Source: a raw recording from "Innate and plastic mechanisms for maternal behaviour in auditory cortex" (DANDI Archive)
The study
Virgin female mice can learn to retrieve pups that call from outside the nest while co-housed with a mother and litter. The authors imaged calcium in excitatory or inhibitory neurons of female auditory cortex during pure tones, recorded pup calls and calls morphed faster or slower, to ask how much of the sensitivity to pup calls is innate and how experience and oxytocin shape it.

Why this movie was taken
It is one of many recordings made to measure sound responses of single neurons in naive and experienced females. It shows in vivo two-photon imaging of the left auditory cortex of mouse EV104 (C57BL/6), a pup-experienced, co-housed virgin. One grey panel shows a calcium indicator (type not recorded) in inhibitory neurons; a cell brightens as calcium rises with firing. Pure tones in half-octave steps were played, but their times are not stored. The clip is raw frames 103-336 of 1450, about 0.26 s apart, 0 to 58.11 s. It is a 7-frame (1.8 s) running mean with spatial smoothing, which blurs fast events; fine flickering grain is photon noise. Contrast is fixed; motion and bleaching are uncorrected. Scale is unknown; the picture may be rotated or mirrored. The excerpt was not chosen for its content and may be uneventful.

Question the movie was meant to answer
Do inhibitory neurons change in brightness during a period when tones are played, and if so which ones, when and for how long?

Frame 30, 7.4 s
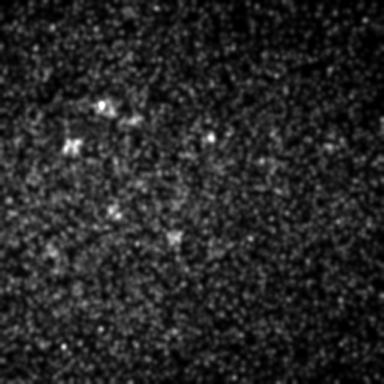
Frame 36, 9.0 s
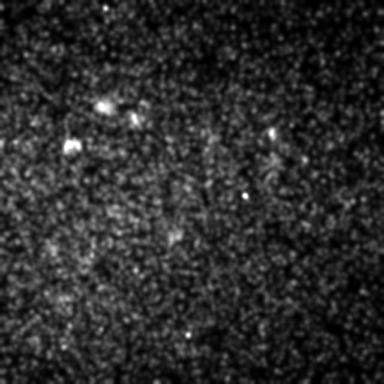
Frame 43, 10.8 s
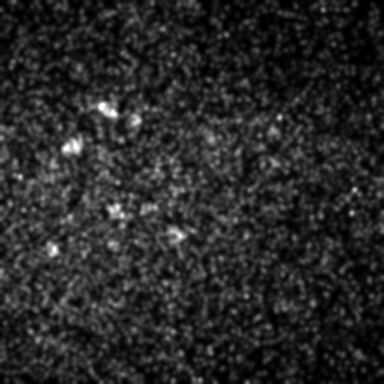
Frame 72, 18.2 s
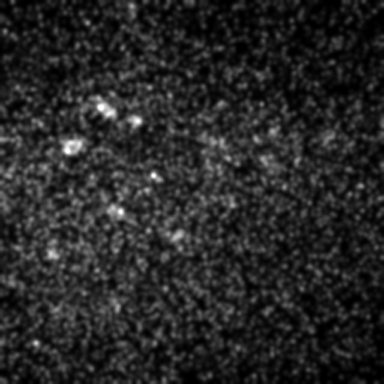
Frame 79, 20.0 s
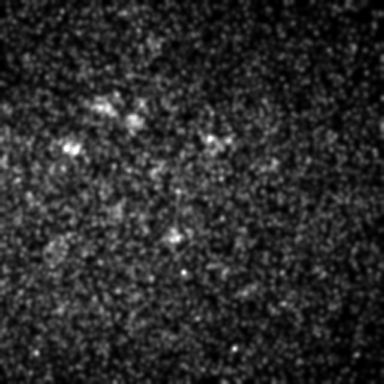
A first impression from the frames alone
Inhibitory processes brighten together on a lattice of about five seconds. Seen: brief diffuse rises peak near 4.4, 9.5, 14.1, 19.2, 29.7, 35.1, 39.4, 49.7 and 55.3 s, close to steps of about 5.1 s. Most bright somata hardly change, and the weakly labelled corner stays dark, so a uniform gain change is unlikely. Known: tones reach cortical inhibitory neurons through the thalamus and local excitatory cells. Inference: a paced tone series drives summed calcium entry into many fine processes. Tone times are not stored, and a stimulus-locked movement could mimic the rhythm.

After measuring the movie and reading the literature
Diffuse inhibitory signal follows a 5-second grid
In one 58-second clip, the faint glow between labelled inhibitory neurons of mouse auditory cortex brightens in steps starting near multiples of 20 camera frames (5.12 s), and clips from two other mice show the same timing once time-averaging is undone, so these are probably ordinary tone responses, although tone times were not stored.

Two decisive tests are missing: tone times were not stored, and no silent recording is available. The tone link is therefore inferred. A check without deconvolution also came out weak: the grid phase gave p = 0.054 in this clip and passed in only 1 of 3 held-out tone clips.

What is seen is firm. With bright bodies masked, diffuse light rises at 9 of 9 listed times. Its best period is 20 raw frames, 5.12 s, though only p = 0.034 against smoothed noise. After undoing the running mean, which recovers synthetic event starts within one frame, 9 of 11 larger events begin within two frames of a multiple of 20; with every small bump it is 11 of 26. The response peaks two frames after the grid frame and lasts about 1.5 s; 2 of 11 grid points are empty.

The same absolute phase was tested in other clips. It holds in tone clips from 2 other mice (8 of 11 and 6 of 8 larger events), is only a trend in this mouse's second tone clip (6 of 16), and is absent from its pup-call clip; the three tone clips pooled give p <= 0.00025. Other statistics were less favourable, ranking the predicted phase 1st, 4th and 9th of 20. A stimulus clock shared with acquisition is the simplest account, about 80% likely.

A gain change is unlikely but not for the reader's reason: the dark corner does rise slightly. Eight bright somata, pooled, rise 3.7±0.8 units where gain predicts 6.5. So somata are not flat, yet singly only 2 of 8 follow the grid and 0 of 8 do after subtracting their surroundings. Lateral movement does not follow the grid; axial movement is untestable.

The diffuse rise is equally strong 3 to 60 pixels from visible bodies, which argues against in-plane blur. It cannot distinguish fine processes from out-of-focus cell bodies. Thalamic or local excitatory drive is background knowledge and was not tested.

Stimulus-driven neuropil is known in visual cortex (PMC5519560), and pooled PV and SOM responses to sound in auditory cortex (PMC5876454). The source paper could not be opened, but sound responses of these cells were its aim. The finding is ordinary; what it adds is a testable 20-frame grid for recovering tone times, to be checked on all 1450 frames and the authors' logs.

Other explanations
1. Global gain or laser change every 20 frames (about 4%). For: dF scales with offset-corrected baseline and the dark corner rises a little; in EV40 and NV28 the dark area also follows the phase (p = 0.0135, 0.054). Against: 8 pooled somata fall short of gain by 2.85±1.07, sizes vary, 2 of 11 grid points empty, pup-call clip absent.
2. Sound-evoked movement (about 5%). For: would share the sound clock; axial motion untestable. Against: lateral shift does not follow the grid, soma contrast rises.
3. Acquisition artefact tied to file frames (about 3%). For: the period is an exact integer of frames. Against: variable size, scales with label, absent from 1 of 2 non-tone clips.
4. Spontaneous or arousal-linked synchrony looking periodic (about 7%). For: large off-grid events in the EV104 repeat and EV105, modest single-clip p, weak deconvolution-free tests. Against: agreement of phase across 3 mice, pooled p <= 0.00025.
5. Blood volume (about 1%): too fast, positive sign.
6. Within the tone reading, out-of-focus somata rather than processes: about 40% as the main source.

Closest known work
Nearest opened: PMC5519560, visually evoked neuropil in mouse V1 is stronger and more reliable than neighbouring somata; noise correlations coherent to at least 200 um. Same: diffuse, coherent sensory-driven signal. Differs: vision, mixed excitatory and inhibitory processes, known stimulus times.
PMC5876454 (opened in part): sound-evoked population responses of PV and SOM cells in mouse auditory cortex, widefield, plus two-photon of individual neurons. Same: pooled inhibitory calcium to sound. Differs: known sound times; no two-photon neuropil claim in the passages seen.
PMC10345144 (opened in part): A1 cell-type imaging, tones paced at 3 s, neuropil subtracted.
PMC4460767 (opened in part): A1 VIP cells driven by tones, patch recording.
PMC8387235 (opened in part): related co-housing study with Syn-GCaMP6s photometry, not inhibitory-specific.
PMC3949116 searched for neuropil, no match. PMC5614559 seen in list only.
Left as new: only the recovered 20-frame grid for this dataset, a technical point.

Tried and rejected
Same tone order in two mice: r = 0.60, p = 0.09, 9 shared points, not relied on. Repeating tone cycle of 2-12 steps: none. Tone-specific maps: raw event-map correlations between about 0 and 0.3, residual 0.02, no claim. Deconvolution-free phase test: p = 0.054 main, 0.35, 0.46 and 0.009 in held-out tone clips; it uses a broad 7-of-20 window after 1.8 s averaging, so power is low in 7-frame clips, but it is counted against. A single responding soma: not significant (p = 0.052-0.066), claim narrowed.
COULD PROCESSING HAVE MADE IT? The 7-frame running mean widens events and can make noise look wavy, but has no 20-frame scale and was in the null (p = 0.034). Deconvolution could sharpen noise, yet recovers synthetic starts within one frame. The fixed contrast clips 1.3% of pixels at zero, slightly shrinking dark-area changes. There is no depth projection. The 58 s excerpt gives only about 11 grid points, so chance alignment in one clip is a real risk.

